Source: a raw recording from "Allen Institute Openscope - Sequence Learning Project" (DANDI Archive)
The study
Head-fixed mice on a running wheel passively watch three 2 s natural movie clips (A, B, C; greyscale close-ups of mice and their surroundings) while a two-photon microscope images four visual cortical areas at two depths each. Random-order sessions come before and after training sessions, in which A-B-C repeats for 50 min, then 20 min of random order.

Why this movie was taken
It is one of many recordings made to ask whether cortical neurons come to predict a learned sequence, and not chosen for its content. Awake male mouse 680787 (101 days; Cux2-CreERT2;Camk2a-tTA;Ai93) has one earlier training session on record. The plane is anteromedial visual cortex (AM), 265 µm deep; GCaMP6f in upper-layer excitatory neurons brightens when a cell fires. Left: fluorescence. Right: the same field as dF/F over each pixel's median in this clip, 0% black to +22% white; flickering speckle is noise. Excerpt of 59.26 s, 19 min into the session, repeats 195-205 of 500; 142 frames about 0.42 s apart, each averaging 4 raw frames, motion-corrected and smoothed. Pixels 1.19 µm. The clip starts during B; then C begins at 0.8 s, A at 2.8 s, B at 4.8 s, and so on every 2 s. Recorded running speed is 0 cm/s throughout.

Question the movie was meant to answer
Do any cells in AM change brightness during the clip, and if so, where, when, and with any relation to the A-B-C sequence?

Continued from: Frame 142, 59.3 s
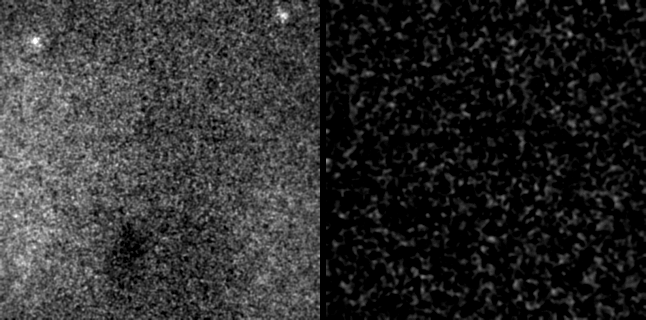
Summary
In this AM plane, spikes in upper-layer excitatory neurons admit calcium and GCaMP6f brightens, so soma-like transients report recent firing, while diffuse neuropil signal pools many fine dendrites and axons. Two compact sources stayed bright at rest and most of the population was silent. One of the two burst beyond the dF/F ceiling late in B (6.3 s and 18.5 s) and in mid-C (55.9 s); after the first burst it fired a second volley in mid-C (8.0 s). It stayed above the ceiling for about 3 s, 1.3 s and under 1 s respectively, and rose weakly in the B between the first two bursts (12.2 s).

Weaker transients recurred at fixed sites. An edge cell fired at the B-to-C switch (0.8 and 24.8 s), and perhaps late in A (16.4 s). A neighbour of the other resting cell fired from C into A (peak 8.8 s) and in B (24.0 s weakly, 36.1 and 53.4 to 53.8 s). A central cell fired from C into A (peak 3.4 s), early in C (13.0 s) and at the C-to-A switch (50.9 s). A small source appeared once in C (43.3 s). Puncta along one side rose in mid-B in each of the first four cycles (5.9, 11.8 to 12.6, 18.1 and 24.0 s) and then nearly stopped. Broad neuropil also rose, weakly, across about seven of ten C-to-A switches. By 59.3 s the plane was near rest.

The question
Partly answered. Some AM cells do change brightness: 6.3, 8.0, 18.5 and 55.9 s show the bursting neuron most clearly, and 0.8, 24.8, 36.1 and 50.9 s show weaker, probable firing elsewhere. The clearest relation to A-B-C is local and temporary: the side puncta were raised in mid-B in four cycles out of four, hardly at other phases, and were near rest in the last five Bs apart from one brief spot at 54.2 s. Broad neuropil tended to step up as A began, with variable size. No single cell followed a clip reliably: the strongest burst late in two of nine completed Bs and in mid-C twice, and the edge cell fired at two of ten C onsets. Each frame pools 0.42 s, so firing at a switch cannot be assigned to the clip before or after it. Silence here also does not exclude a few spikes: in wide-field imaging of this mouse line, one- and two-spike events were detected only 16% and 24% of the time at a 1% false-positive rate (PMC8060029). About ten fixed-order repeats cannot separate tuning, prediction and spontaneous firing; random-order sessions are needed.

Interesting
1. The bursting neuron fired at two phases, late B and about 1.1 s into C, each in only two cycles. It may have two preferred movie moments with variable gain; in V1, natural-movie responses come as brief episodes with stable timing but changing strength (PMC8397750). Low to moderate confidence, with four volleys. Unclipped traces with spike inference over all 500 repeats would test it.

2. The mid-B puncta faded after four cycles while the clip stayed the same. Adaptation, or a change in arousal without running, could have removed the drive. Moderate confidence in the pattern, low in the cause. Pupil tracking, and the same sites followed over the whole session, would separate these.

3. Broad neuropil rose at the C-to-A switch by amounts that varied from cycle to cycle, and on average more in bright neuropil than in the vessel shadow. That argues against screen light as the main cause, since the same clips repeat, and fits shared input to the opening of A, or arousal. In comparable clips from V1 of this mouse and from PM of another, broad fluorescence follows the sequence too. Low confidence for AM. A calcium-insensitive fluorophore and grey-screen periods would test it.

